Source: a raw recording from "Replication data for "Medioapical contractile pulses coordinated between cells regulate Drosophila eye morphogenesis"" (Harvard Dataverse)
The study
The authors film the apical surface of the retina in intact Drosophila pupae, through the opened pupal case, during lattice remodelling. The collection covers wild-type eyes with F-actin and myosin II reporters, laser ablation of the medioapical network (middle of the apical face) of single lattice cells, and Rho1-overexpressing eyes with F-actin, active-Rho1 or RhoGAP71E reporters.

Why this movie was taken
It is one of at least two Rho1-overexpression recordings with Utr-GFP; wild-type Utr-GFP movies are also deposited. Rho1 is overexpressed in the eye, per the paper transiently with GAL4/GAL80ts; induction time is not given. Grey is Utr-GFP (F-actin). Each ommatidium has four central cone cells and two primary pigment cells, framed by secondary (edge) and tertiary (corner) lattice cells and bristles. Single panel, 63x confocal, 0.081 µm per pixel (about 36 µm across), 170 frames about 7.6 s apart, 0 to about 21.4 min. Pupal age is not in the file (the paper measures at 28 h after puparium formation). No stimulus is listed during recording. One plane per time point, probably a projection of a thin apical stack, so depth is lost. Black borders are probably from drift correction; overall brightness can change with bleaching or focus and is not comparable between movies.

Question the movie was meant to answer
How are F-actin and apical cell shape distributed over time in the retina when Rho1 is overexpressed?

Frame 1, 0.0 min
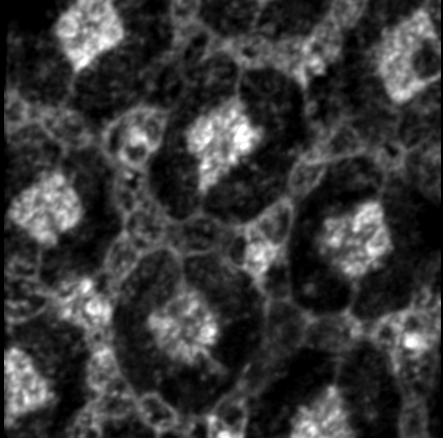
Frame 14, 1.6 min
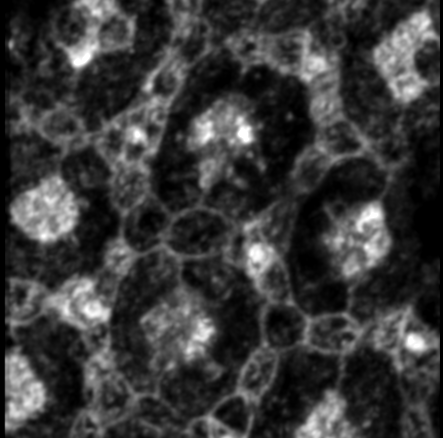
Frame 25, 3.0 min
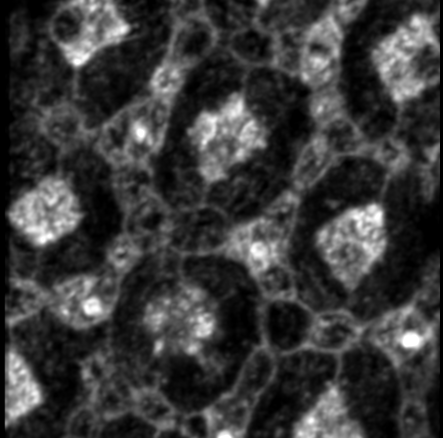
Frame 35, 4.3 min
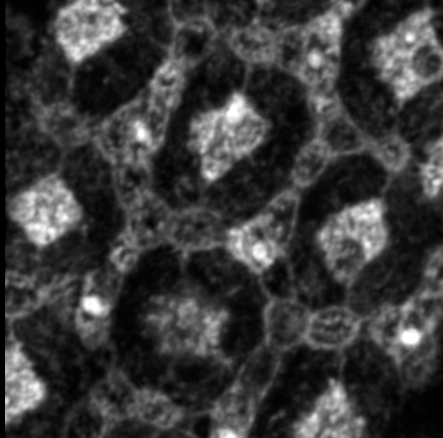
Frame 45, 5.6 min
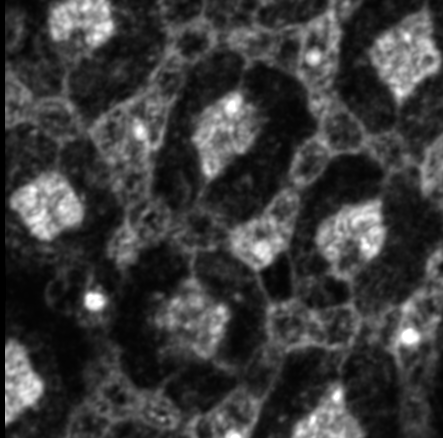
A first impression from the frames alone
Single cone cells repeatedly lose and rebuild apical F-actin, independently of their siblings. Frames: the upper-left cluster has a cleared cell near 1, 6.5-8 and 14.5-17 min and is full between; left, right-hand, upper-right and upper-central clusters also lose and regain single-cell patches. Siblings remain dense, which argues against focus alone. The background frames pulsing as a lattice-cell behaviour. The notes' comparison (all eight clusters here, against two of sixteen sampled wild-type clusters with any hole) suggests enhancement by Rho1, but duration, sampling and perhaps age differ. Inference: excess Rho1 may push a normally stable cone network into an excitable or oscillatory regime, for example through stronger RhoGAP feedback.

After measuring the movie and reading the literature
Lens cells lose and regain surface actin
In two fly eyes making extra Rho1, 28 of 48 lens-forming cone cells lost much of the actin on their exposed face for minutes in a 12-minute window, often regaining it later, against 3 of 92 cells in two normal eyes; whether Rho1 itself causes the difference is untested.

What could not be tested comes first. There are only two eyes per genotype, age and temperature history are not matched, and there is no depth, myosin or active-Rho1 information in these cells. The source paper could not be opened. So the cause of the difference described here, and any feedback mechanism, is untested.

What is seen is clear. Cone cells form the four-cell centre of each ommatidium and carry a dense apical actin mesh. In this Rho1-overexpressing eye the mesh of a single cell can fade in about a minute, leaving a dark rounded patch inside a thin outline, and come back over the next minutes. I counted 30 such events in 17 of 24 cells, and 26 in 18 of 24 cells in the second Rho1 eye. In equal 12.3 min windows, 28 of 48 Rho1 cells had an event against 3 of 92 wild-type cells. The order holds at all four thresholds tried, although at the loosest 12 of 92 wild-type cells score. By area, 11 of 12 Rho1 clusters and 2 of 23 wild-type clusters show a large cleared patch, and blurring plus noise does not remove the Rho1 events. One wild-type cell shows an unmistakable hole, so this is a rare normal behaviour made common, not a new one.

Several parts of the first reading shrink. Only 25 of 56 Rho1 events are full loss followed by full recovery, and only 2 of 48 cells complete two such cycles, so "repeatedly" describes the field and a few cells rather than each cell. Siblings are not reliably dense: another sibling is also low in 26 of 56 events. Overlap is at chance in one eye and above it in the other, with weak positive correlation. Intervals are irregular and no actin build-up precedes loss. An oscillator is not supported.

Could the projection have produced it? Whole-cluster defocus did affect two edge clusters, now excluded. For the rest the outline stays in plane, and centre and periphery fade together rather than centre first (42 events), which disfavours a rising dome. A single cell moving as a whole remains possible, and one cell ends as an empty black disc. Three of 56 events abut frame jumps.

Pulsing medial myosin in wild-type cone cells is published (PMC8180261), as are altered cortical dynamics when Rho regulators are raised (PMC10659369). What remains, if the source paper does not report it, is the actin clearing itself and its tally in Rho1 against wild-type eyes.

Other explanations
1. Age, temperature shift, background or health, not Rho1: about 35-40%. For: wild-type clusters are more elongated and genotype is fully confounded with batch. Cannot be tested here.

2. One cell bulging or sinking out of the projected slab: about 15-20%. For: rounded patches and one empty disc. Against: no centre-first loss, outline remains. A cell moving as a whole is not excluded without z.

3. Whole-cluster focus change: about 5% for the main events; siblings and outline remain. It does explain part of the two edge clusters in the second Rho1 eye, excluded in checks, and may contribute to positive sibling correlation.

4. Poorer wild-type image quality hiding events: <10%. Degraded Rho1 movies still give 6/6 or 5/6 clusters. Against my reading: at loose settings wild-type Eye 3 gives 7/12 clusters at area >0.8 um2 and 9/48 cells at threshold 0.6, and the detector misses one visible wild-type edge hole. The ratio is therefore approximate.

5. Dying cell: possible for the single persistent black disc only.

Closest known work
PMC8180261 (opened, passages), nearest: pulsatile apical-medial MyoII meshworks in wild-type cone cells, live. Same cells and pulsing medial network; differs in myosin not F-actin, no Rho1 overexpression, and no emptying/refilling in passages read. Left as new: the count of F-actin clearing in Rho1 versus wild-type cone cells.

PMC10659369 (opened, passages): RhoGEF2 plus C-GAP co-overexpression gives actomyosin waves, RhoGEF2 alone larger pulses, in embryos. Rho-regulator dose changes cortical dynamics; other tissue and genes.

PMC12848579 (opened, passages): reviews medial pulses in lattice and primary cells; excludes cone cells from its analysis.

PMC5443664 (opened, passages): cone-cell contractility, 10 min frames, too slow.

PMC3174941 (abstract only): DRhoGEF2 overexpression lengthens amnioserosa contractions.

PMC10737437 (source): could not be opened.

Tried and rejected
Darkest-disc detector: high baseline at cluster edges in Rho1 movies, replaced by per-cell and area measures. Pre-loss actin peak: group mean flat. Regular period: ten intervals of 5-16 min. Strict repeated cycles: 2 of 48 Rho1 cells. Sibling independence: chance overlap in one eye, excess in the other. Centre-first doming: not found, 12 of 42 against 12 edge-first. Black-disc area before frame 126 leaked into background, discarded. My earlier statement that no event coincides with frame jumps was untested; three of 56 do. That cleared patches widen is seen by eye only, not measured.

